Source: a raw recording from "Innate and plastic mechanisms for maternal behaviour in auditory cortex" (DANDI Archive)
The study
Mouse pups away from the nest emit ultrasonic distress calls, and virgin females can learn to retrieve them while co-housed with a mother and litter. The authors image calcium in excitatory or inhibitory auditory cortex neurons of female mice during tones, recorded pup calls and altered calls, to ask how much sensitivity to calls is innate and how experience and oxytocin shape it.

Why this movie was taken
It is one of many recordings made at baseline, first retrieval and later stages. This virgin female (NV37, C57BL/6), tested for retrieval every 12 h, was imaged in vivo 24 h after first retrieving. Pitch-shifted versions of a pup call were played; the session name suggests call 71b, listed as a prototype, shifted by 3, 6 and 9 semitones (our reading). Sound times are not stored, so changes cannot be tied to particular sounds. One grey two-photon panel shows a calcium indicator (type not recorded) in excitatory neurons; cells brighten as calcium rises with firing. The clip is 232 frames, about 0.26 s apart (0-59.14 s), excerpted from raw frames 581-814 of 980. A 3-frame running mean (0.8 s) blurs fast events; smoothing is light, contrast fixed (gamma 0.7). No motion or bleaching correction; scale not recorded; orientation may be rotated or mirrored.

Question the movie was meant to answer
Does calcium change in individual excitatory neurons while pitch-shifted pup calls are played, and if so in which cells, when and how strongly?

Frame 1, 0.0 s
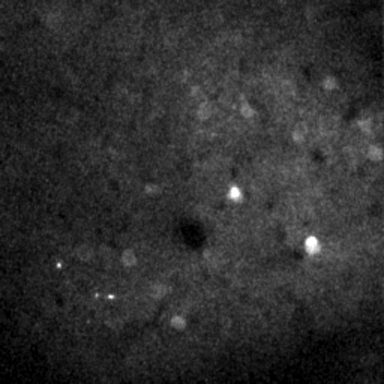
This is a layer of auditory cortex in a living female mouse, where excitatory neurons carry a calcium indicator. When such a neuron fires, calcium enters through voltage-gated channels and the indicator brightens within a fraction of a second, then fades over about a second or more as pumps clear the ion, so brightness is a delayed, indirect readout of spiking. In the auditory cortex of awake rats, a sound typically drives fewer than 5% of neurons strongly at any instant (PMC2214813). This female began retrieving pups 24 h ago, and the experiment asks which of her neurons still respond when a pup call is shifted in pitch.

At present most of the population looks quiet: about a dozen cell bodies stand only slightly above the diffuse neuropil, the mesh of dendrites and axons that also contains indicator. Two somata are far brighter and near saturation. They may be firing, but they could equally be overfilled with indicator or unhealthy with chronically raised calcium; only changes over time will distinguish these. The tiny intense spots are too small for somata; they could be active axons or dendrites cut across, or autofluorescent granules. The large dark round gap is probably a blood vessel in cross-section, which excludes the indicator.

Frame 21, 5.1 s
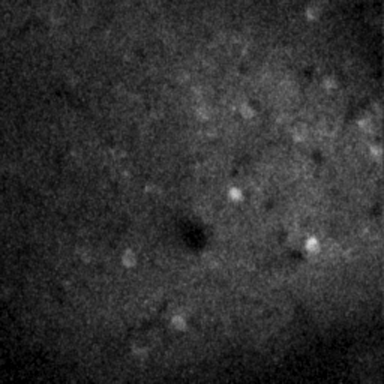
The two brightest neurons now clear calcium together, losing roughly half their signal above the neuropil in about four seconds while most dimmer cells hold their level. This fits strong firing before the clip began, or spiking that tapers off, although early saturation hides the true peak. A sliding focal plane is an unlikely cause, because the fine texture of the neuropil and the steady somata stay the same.

The tiny intense spots lose half their light in under a second and are gone by about three seconds. In steady tissue this smooth decay fits calcium leaving active axons or dendrites better than granules. Other small spots appear briefly elsewhere, probably neurites too.

One soma near the upper edge rises from faint to clear between 2.0 and 2.8 s, stays high to about 3.8 s and has lost half its signal by 5.1 s. A fainter soma beyond the lower-border cell follows at 4.1-4.6 s. A fast rise and slower fall in place point to short bursts of spikes, whether evoked by sound or spontaneous.

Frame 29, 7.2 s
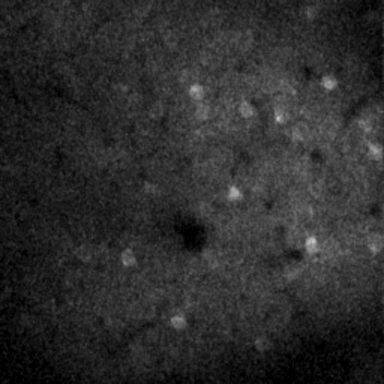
Several excitatory neurons now fire briefly, in two small groups about a second apart. Between 5.4 and 6.1 s a ring-shaped soma near the right edge, a soma below it, a faint one near the lower border and a small intense spot on a dim soma all brighten. The ring, with indicator in cytoplasm but not nucleus, is typical of healthy neurons. It has lost most of its signal by 6.9 s, as expected if a short burst of spikes let calcium in and pumps then cleared it, although the smoothing hides the true rise and decay. Two other upper somata brighten by 7.2 s.

The diffuse neuropil brightens with the first group, by about 5-8% around 6 s, and sinks again by 7 s, even between the active cells. Many axons and dendrites therefore probably carry calcium at once, which makes shared input to these cells more likely than chance or a depth shift. The central bright soma reaches a low near 6.7 s and begins to recover by 7.2 s. The groups might be driven by successive sounds or by spontaneous cortical activity; without sound times, neither can be assigned.

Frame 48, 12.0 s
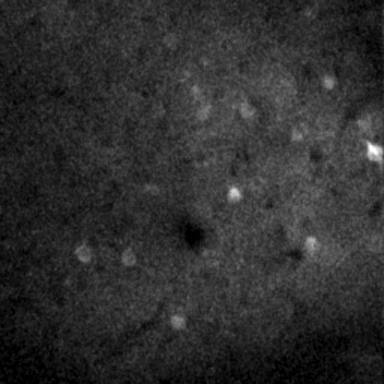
Single excitatory neurons now fire one after another rather than together, and one does so strongly. Between 11.5 and 12.0 s a soma at the right edge jumps from faint to the brightest cell in view, while the cell just above it stays dim. A sharp rise confined to one cell is best explained by a burst of spikes letting in calcium. On the other side of the dark gap, a soma barely visible at 9.7 s has brightened by 10.5 s and then slowly fades as a ring, as expected if calcium is being cleared after a short burst.

The central neuron fires as well: its signal climbs by about 70% between 9.5 and 10.2 s, close to the start of the ring's rise, then declines over the next second or two. Its earlier fading was therefore calcium clearance rather than bleaching, and the cell can reload. The lower-right soma only dims slightly.

The two upper somata that were rising at 7.2 s peak near 7.7 s and decline, one of them losing half its signal in under a second. Whether different call versions recruit these different cells, or they fire spontaneously, remains open.

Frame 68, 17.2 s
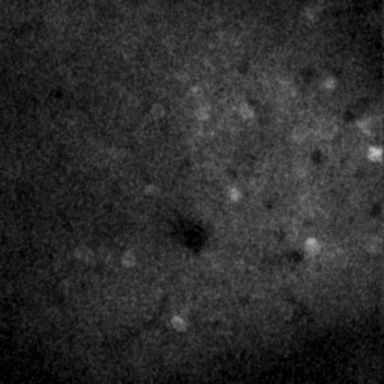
The strongly firing neuron at the right edge is now clearing its calcium load. Its soma is brightest around 12.5-12.8 s, then dims over more than four seconds and is still well above its faint starting level at 17.2 s. A short pointed extension, probably the base of a dendrite, is bright with the soma and fades by about 16.4 s. Thin processes have more membrane per volume and usually clear calcium faster. The slow decline suggests a long burst, or further spikes after the first, rather than a single spike.

The outer ring-shaped soma beyond the dark gap sinks almost into the neuropil, while its neighbour stays visible. The central soma keeps clearing the load from its burst at 10 s, but the lower-border cell holds steady, so general bleaching is unlikely. The upper-edge soma that fired near 3 s brightens again at 16.1-16.4 s, more weakly. A repeat rise in the same place fits a few spikes better than a focus change. No other cell matches the right-edge response, so strong activity remains sparse.

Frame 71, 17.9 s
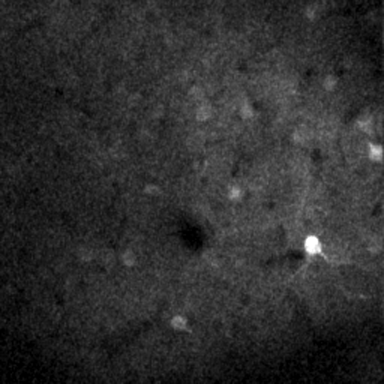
The lower-right neuron now fires a strong burst, flooding its cell body and dendrites with calcium. Its soma is moderate at 17.2 s, much brighter by 17.4 s and largely saturated by 17.7-17.9 s, so the peak is hidden and may still be rising. A short process leaves its lower side by 17.7 s, and a fainter one runs from the opposite side of its base by 17.9 s. These are probably basal dendrites: spikes travelling back into them, along with synaptic input, could open their calcium channels. The smoothing blurs any true order between soma and dendrites.

A large rise after a slow fall weakens the first note's suggestion that this cell was overfilled or unhealthy, and makes firing a better explanation for its early brightness.

The lower-border cell also shows a short process, but its soma barely changes, so this may be a brief dendritic event or another cell's neurite passing beside it. The tissue shifts sideways for well under a second as the burst begins, far too little to mimic it. The right-edge cell remains elevated without matching this rise. Again one neuron fires strongly while its neighbours do not, and its trigger is unknown.

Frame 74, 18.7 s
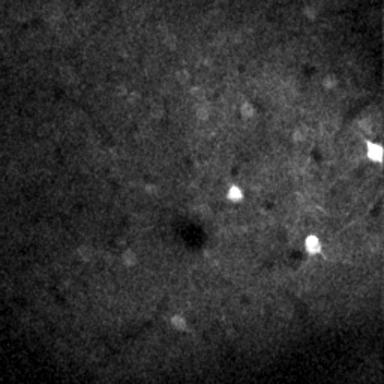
Two more excitatory neurons now join the lower-right cell in strong firing, so three widely separated neurons load with calcium within about a second. The right-edge cell, still carrying residual calcium, brightens again by 18.2 s and saturates by 18.4-18.7 s, which fits a second burst; its pointed process lights up with it. The central soma follows, rising at 18.4 s and saturating by 18.7 s. This large rise makes firing a better explanation than overfilling for its earlier brightness too.

The lower-right soma stays near saturation while its basal processes fade, as expected if thin dendrites clear calcium faster than the soma. Faint processes also appear between it and the right-edge cell; their parent cells are unclear.

Most other somata hold steady, but the diffuse neuropil brightens by several percent as the three cells load, so many fine axons and dendrites are probably active too. This makes shared input, perhaps one sound or a spontaneous network event, the likelier explanation. It could recruit all three cells at different delays, and part of the neuropil signal may come from their own dendrites.

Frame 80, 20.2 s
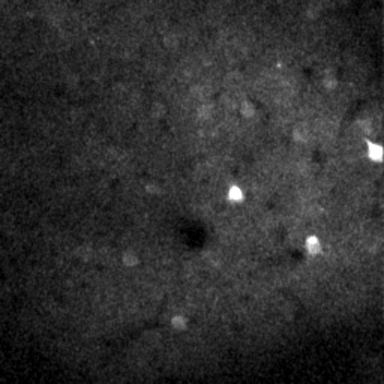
The three active neurons now part ways: the lower-right cell, which fired first, is clearing calcium, while the central and right-edge cells stay saturated through 20.2 s. Those two may still be spiking or may simply be holding a large calcium load; saturation hides the difference.

In the lower-right neuron, the process fades by about 19.5 s and the lower part of the soma dims steadily, losing about 40% between 19 and 20 s, while the upper part remains saturated. The upper part is simply brighter, so its decline stays hidden for longer; the two parts need not be different cells.

The faint processes among the three cells, including one near the central soma at 18.9-19.5 s, have mostly faded by 20.0 s, and the diffuse neuropil sinks back with them. This fits brief dendritic or axonal calcium clearing faster than somatic calcium. A small intense spot near the upper right appears by 19.5 s and persists, without a visible soma; it is probably an active neurite. Most other cells hold steady, so the strong activity has not spread.

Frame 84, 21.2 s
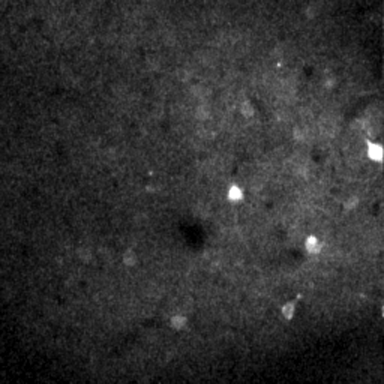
A previously silent excitatory neuron below the lower-right cell now fires, and its calcium fills a ring of cytoplasm and a thin process. The cell is indistinguishable from neuropil at 20.5 s, faint at 20.7 s and clear by 21.0-21.2 s; smoothing alone could spread an abrupt onset over this time. The ring and process brighten together. The process is probably a dendrite, and the dot at its end may be where it bends out of the plane. A cell at the border beyond it brightens at the same time, so the two may share input, with or without a sound.

A faint soma below the right-edge cell also rises sharply from 21.0 s, a small spot left of centre emerges, and the diffuse neuropil on the right-edge cell's side of the field brightens by about 7%. This favours a shared local input over independent firing or tissue movement.

The central and right-edge neurons remain saturated. In the lower-right cell the dimmer lower part keeps fading beneath a still-saturated top, as expected while one unevenly bright soma clears its calcium.

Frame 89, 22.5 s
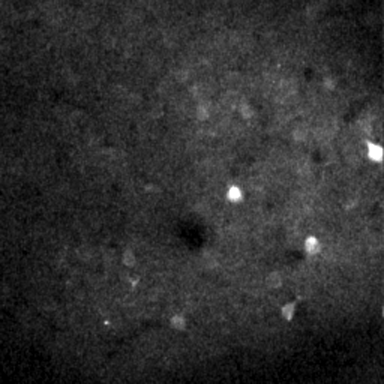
The newly recruited neurons reach their calcium peak and begin to clear, while calcium in the strongest cells stays high. The neuron below the lower-right cell peaks at 21.5-21.8 s and falls by about a fifth by 22.5 s. Its outline stays the same, but its ring becomes less distinct and the bead on its process fades. Slower calcium rise in the nucleus, or light from cytoplasm above and below it, could fill the ring. The border cell follows the same course, which supports shared input.

The soma below the right-edge cell peaks at 21.5-21.8 s and loses half its signal by 22.5 s, a brief transient. Two small spots fade, while a new spot and a small forked structure, probably a neurite branch, light up abruptly on the far side of the vessel by 22.3-22.5 s. A faint soma just below the lower-right cell also brightens weakly by 22.5 s. These are probably short events in neurites and a few spikes in one cell, because the surrounding texture does not change as it would if the tissue slid through the focal plane.

The central and right-edge neurons remain saturated, so continued spiking cannot be separated from slow clearance.

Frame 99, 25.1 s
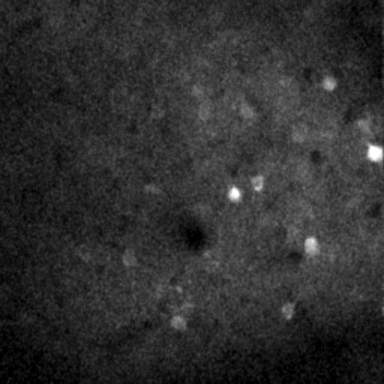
A previously silent excitatory neuron beside the central soma fires a brief burst. Indistinguishable from neuropil at 23.3 s, it is a clear nucleus-sparing ring by 23.8 s, peaks around 24.3 s, and has lost nearly half its signal by 25.1 s while keeping its ring shape. The fast rise, slower fall and steady shape fit calcium entry and clearance. Its bright neighbour shows no matching rise, so closeness alone does not make these cells fire together. A soma near the upper right also brightens from about 24.3 s, perhaps the start of its own transient.

The earlier strong responders are now recovering. The central soma's saturated core shrinks, the right-edge cell's process fades by 25.1 s, and the lower-right cell's top drops out of saturation, so its soma looks more even, as one unevenly bright cell should. Below it, the ring-like cell brightens slightly again to about 23.6 s, as does the border cell beside it, before both resume clearing and the process is lost. A few more spikes in both could produce this. The forked structure and spot beyond the vessel go dark by about 24 s, after less than two seconds. Whether a call triggered the new burst remains unknown.

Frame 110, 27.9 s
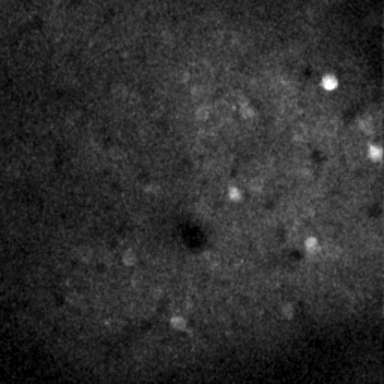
The upper-right neuron now takes over as the most active cell while the earlier responders clear their calcium. Its soma, already raised at 25.1 s, holds a modest plateau until about 26.9 s, then climbs to near saturation by 27.9 s. This second, steeper rise suggests weak firing followed by a stronger burst. It keeps its position and round outline, and its neighbours do not brighten with it, so firing fits better than a depth shift.

The neuron beside the central soma sinks almost into the neuropil by 27.9 s, completing a transient with roughly a one-second rise and a fall of three seconds or more. The central soma fades steadily out of saturation, and the right-edge cell follows more slowly, so its spiking may have tapered off later. The ring-like cell below the lower-right soma also dims.

A thin process below the right-edge cell lights up in two aligned segments at 25.3-26.1 s and is gone by 26.6 s. It is probably a briefly active dendrite or axon whose parent cell is out of plane.

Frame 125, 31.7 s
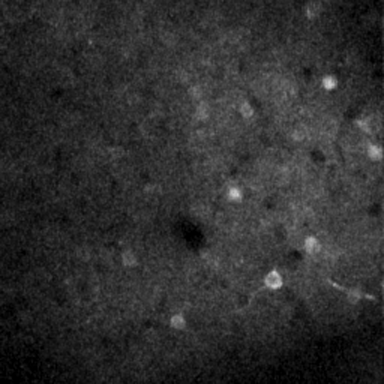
An excitatory neuron below and beside the lower-right cell now fires, probably in a burst. It had brightened faintly near 22.5 s; lost in neuropil at 30.5 s, it is a faint ring at 31.2 s and a bright one at 31.7 s, with a thin process, probably a dendrite, lit too. The dark nucleus and steady neighbours favour calcium entry over a depth shift. It is not the ring-like cell farther below, which has faded out.

Nearby, a dim soma flanked by two brighter process segments appears by 31.2 s, just before the ring peaks. The segments may be its dendrites or a neurite crossing it, and shared input is possible but unproven.

Earlier, at 28.2-28.9 s, the upper-edge soma that fired near 3 s bursts again, just as thin processes light up between the central, right-edge and lower-right cells and a spot flares near the upper-left corner. The processes are nearly gone by 30.5 s. The upper-edge cell is too far away to be their obvious parent, but a common input could reach them all.

The upper-right neuron clears its calcium from near saturation over about four seconds, and the right-edge cell keeps declining. The central soma rises by about half between 30.2 and 31.0 s, a small burst of its own.

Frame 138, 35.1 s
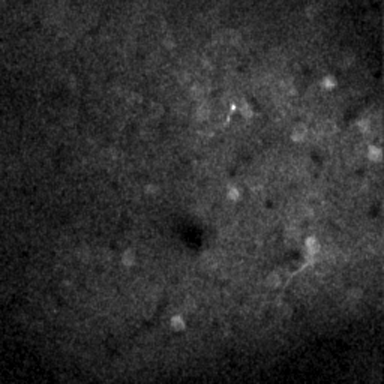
A second neuron, tucked against the lower side of the lower-right cell, now fires. From 34.8 s a small soma just below the lower-right soma lights up with a thin process running away from it, and by 35.1 s both are bright. The lower-right soma itself does not brighten. Its own burst at 17.9 s lit different processes and barely changed this spot, so the process belongs to the new cell rather than to the lower-right neuron.

The ring-shaped neuron that had just fired clears its calcium, faster in its thin process than in its body. The process is faint by 32.3 s and lost by about 32.8-33.3 s, whereas the soma fades over about three seconds. The process segments flanking the dim soma also fade by about 33.3 s, consistent with shared input but not proof of it. The right-edge cell interrupts its decline with a small rise near 32.5 s, probably a few more spikes, while the central soma resumes its decline.

A further process, beside an upper soma, begins as a dot by 34.6 s and becomes an intense bead with a thin tail by 35.1 s, probably an active neurite.

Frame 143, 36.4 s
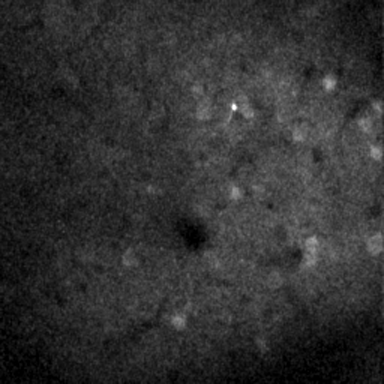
A scattered group of neurons that fired together near 6 s fires together again, about thirty seconds later. By 36.1-36.4 s the soma at the right edge level with the lower-right cell brightens, along with the faint one near the lower border and, weakly, the ring-shaped cell farther up that edge. A cell still higher on the edge also rises. The diffuse neuropil brightens by several percent at the same time, as it did in the first event. The return of the same members with the neuropil favours a shared input, such as a repeated sound or a recurring spontaneous pattern, over a depth shift. A brief sideways movement, less than a tenth of a soma's width and over by 36 s, cannot light these cells selectively.

The neuron beneath the lower-right cell loses its process by about 35.6-36.1 s while its soma stays bright, again as thin processes usually clear calcium first. The pair therefore looks like one two-lobed body, although only the lower cell has fired.

The bead beside the upper soma stays saturated while its tail thins, consistent with calcium lingering longer in a varicosity.

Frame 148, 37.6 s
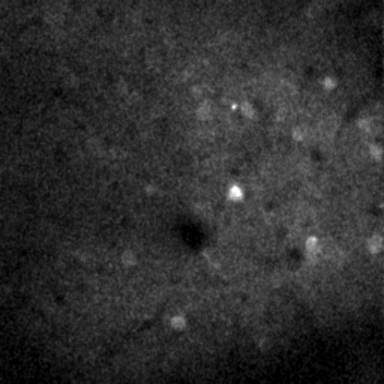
The central excitatory neuron fires another strong burst, its largest since 18.4 s. Its soma is dim through 36.9 s, begins to brighten by 37.1 s, and climbs to near saturation by 37.6 s. Other somata do not rise to match, so spike-driven calcium entry explains this far better than a focus change. The cell had returned close to its resting level first, so its calcium clearance still works, which again argues against chronic overload. This time the right-edge cell that fired with it earlier does not join and dims slightly, so the two are not obligatorily coupled.

The lower-right soma starts to brighten modestly at 37.4-37.6 s, just after the central one, while the small soma tucked beneath it keeps fading. Opposite changes confirm that these are two cells. The group recruited at 36 s peaks around 36.9-37.1 s; its lower-border member then falls quickly and its right-edge member slowly, and the diffuse neuropil sinks back.

The bead beside the upper soma shrinks and dims, and its tail is lost by about 37.4 s, as expected when calcium clears from a thin neurite.

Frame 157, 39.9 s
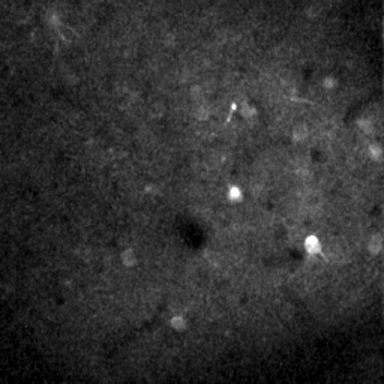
The lower-right excitatory neuron fires another strong burst, joining the central cell, which stays near saturation throughout. It loads in two stages: a slow climb from 37.4 to about 39.2 s, then a jump to saturation by 39.4-39.9 s, as expected if sparse spikes gave way to a burst. The process at its lower side is visible by 39.4 s and clearer by 39.9 s, in the same place as one lit at 17.9 s, so it is probably this cell's own basal dendrite. The small soma beneath it, bright at 36 s, does not join.

The central and lower-right cells began to rise within about half a second of each other, although the central cell reached its peak nearly two seconds earlier. At 18.4 s the central cell came second, so their order is not fixed.

By 39.9 s the bead beside the upper soma flares again and its tail returns, so this is probably a repeatedly active neurite. Another thin process appears toward the upper-right neuron, and a faint hub with radiating branches, probably dendrites, emerges near the upper-left corner from 39.4 s. The diffuse neuropil on the hub's side brightens by about 9% at the same time, so shared input probably recruits these scattered structures.

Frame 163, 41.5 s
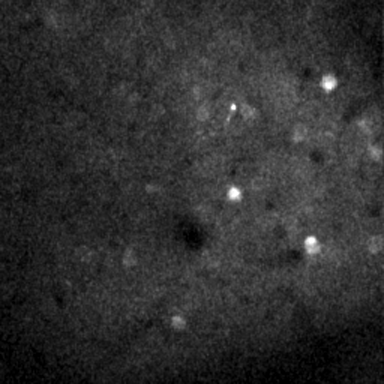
The upper-right excitatory neuron fires its second strong burst, after the one at 27.9 s, just as the central and lower-right cells begin to clear calcium. Its soma stays dim through 40.7 s, rises by 41.0 s and nears saturation by 41.5 s in an unchanged position while its neighbours hold steady, so spiking fits better than a depth shift. This time the rise is direct, without the earlier plateau. The thin process near it is almost gone by 40.5 s, before the soma rises, so it may belong to another cell.

In the lower-right neuron, the basal process is lost by about 41.0 s and the soma begins to dim, its paler lower part first while the brighter top is only just leaving saturation. The upper-left hub also sinks back, consistent with a brief dendritic event. The bead beside the upper soma stays bright until 41.2 s, then shrinks slightly.

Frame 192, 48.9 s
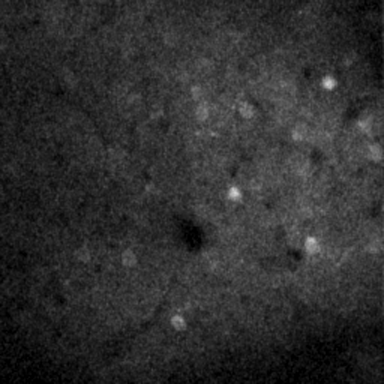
The network is mostly quiet, but the upper-right neuron fires once more before it clears. After its burst at 41.5 s its calcium falls by nearly a third, then climbs again from 43.5 to 44.8 s and only afterwards declines, with a pause near 46.5 s. This second burst explains why the cell stays bright until about 46 s, so slower calcium pumping need not be invoked.

The central cell fades with small interruptions: it rises slightly at 42.2-43.0 s and again at 48.6-48.9 s, when it gains about a quarter, probably a few spikes each time. The lower-right cell declines almost continuously, and its top and lower part look more even as it leaves saturation.

The bead beside the upper soma loses its tail by about 44.0 s and is nearly gone by 46.3 s, while the adjacent soma holds steady. Calcium clearance from an active neurite fits. A spot beside the lower-border cell flares at 44.5-45.1 s and fades by 46.3 s without a clear somatic rise. It also lit briefly near 2 s, so it is probably another intermittently active neurite. Whether sounds were playing during this lull is unknown.

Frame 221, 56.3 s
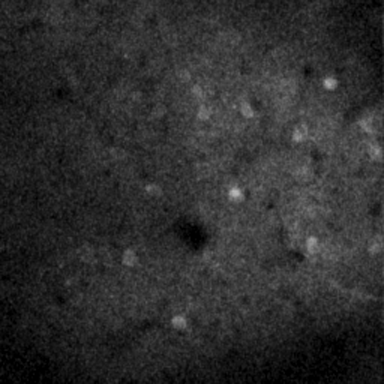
The lull ends as three excitatory neurons fire within about a second. The upper-right soma, still clearing its last load, starts to rise at 49.4 s and peaks near 50.2 s. The central soma begins at 50.2 s and is saturated by 50.7 s. The right-edge cell, nearly silent since it finished clearing, doubles its signal between 49.9 and 50.7 s, much more weakly than at 18.7 s, and the bead beside the upper soma flares from 50.4 s. The diffuse neuropil brightens by several percent around 50 s. Near-simultaneous onsets with a neuropil rise suggest shared input, although chance overlap is possible. The lower-right neuron, which fired with the central cell at 39.9 s, only keeps declining, so active partners change from event to event.

By 56.3 s the upper-right and central cells have dimmed clearly, and the bead is faint by about 54 s without any rise in the soma beside it. A weak soma on the far side of the central cell, near the vessel, brightens twice, near 53.2 and 55.0 s, with another neuropil rise around 54 s. The dim soma and process beyond the lower-right cell, lit at 31 s, begin to brighten again by 56.3 s.

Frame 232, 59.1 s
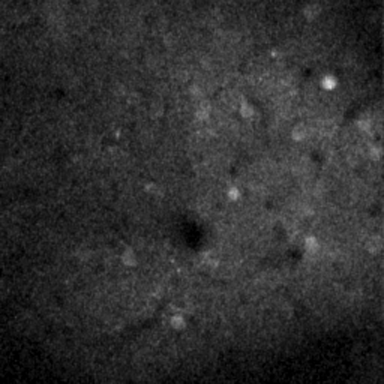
The upper-right excitatory neuron fires again, its sixth calcium rise of the clip, while the central neuron keeps clearing its last load. The upper-right soma is still dim at 57.3 s, brightens clearly by 57.9 s and stays high to 59.1 s. No other established soma rises to match, so a burst of spikes explains this better than a focus change. The two cells followed each other in the previous event, but the central one does not join now, which weakens any idea of fixed coupling between them.

A small spot near the upper-right cell appears by 57.6-57.9 s, peaks around 58.6 s and fades, probably a brief neurite event. The dim soma and process beyond the lower-right cell peak near 57.3 s, along with a slight neuropil rise, and then fade, a weaker repeat of their activity at 31 s. The upper-edge soma that fired near 3, 16 and 28 s begins to brighten once more from 58.4 s and is still rising at the end. The clip ends with one neuron repeatedly active among mostly quiet neighbours; whether any call version drives it cannot be told without sound times.

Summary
Excitatory neurons in this patch of auditory cortex fire sparsely. Spikes let calcium in quickly, and cells clear it over seconds. At 0 s two somata, central and lower-right, were bright, then cleared. Brief transients followed at 2-8 s, the central cell fired at 10 s, and the right-edge cell burst at 11.5-12.5 s. The lower-right cell then saturated with lit dendrites (17.4-17.9 s), and the right-edge and central cells joined by 18.7 s. Brief responders appeared below the lower-right cell (21 s), beside the central cell (24 s), near the lower-right cell (31.7 s) and directly beneath it (35 s). The upper-right cell fired at 27.6 s. The central cell fired again at 37.4 s, the lower-right by 39.4 s, and the upper-right at 41.2 and 44 s. After a lull, the upper-right, central and, weakly, right-edge cells fired within a second (49.4-50.7 s), and the upper-right once more from 57.6 s. The diffuse neuropil brightened by several percent in some of these events. The focal plane stayed stable, so drift does not explain the changes.

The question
The movie answers this partly. Calcium clearly changes in individual excitatory neurons. The strongest changes are in the lower-right (17.9, 39.9 s), right-edge (12.5, 18.7 s), central (10.2, 18.7, 37.6, 50.7 s) and upper-right (7.7, 27.9, 41.7, 44.8, 50.2, 58.4 s) cells, several reaching saturation, which hides their true peaks. Cells at 6, 21, 24 and 31.7 s respond more briefly. Fixed positions, unchanged tissue texture and reversible rises identify firing rather than focus drift. Whether pitch-shifted calls drive any of this, and whether a cell prefers one shift, cannot be judged: sound times are missing, and spontaneous firing could look the same.

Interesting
1. A scattered group (a lower-border soma, a right-edge soma and, weakly the second time, a ring-shaped cell) fires together near 6 s and again near 36.5 s, each time with a neuropil rise of roughly 5-12%. The strongly active cells instead change partners: all but the upper-right at 18 s, central with lower-right at 37-40 s, upper-right with central and right-edge at 50 s. A repeated sound or a recurring spontaneous pattern could recall the group; with two events I am moderately sure it is not chance. Many repeats with sound times, compared with shuffled event times, would test this.

2. A bead beside an upper soma flares repeatedly (35-37, 40-42 and 51 s) while that soma stays steady. It is probably a neurite of another cell with local or propagated calcium. I am moderately sure it is active. Volumetric imaging with a structural marker could trace its parent.

3. The repeatedly active somata look filled and take about three seconds or more to lose half their signal, whereas the ring cells (24, 31.7 s) take little more than one. One brief upper cell (7.7 s) also looks filled, so shape alone does not predict duration. Filled cells may fire longer, or carry indicator in the nucleus, which in other work correlates with poor cell health (PMC4177405). Saturation and focal depth could mislead, so confidence is low. Depth stacks, a nuclear marker and targeted electrical recording would distinguish these.

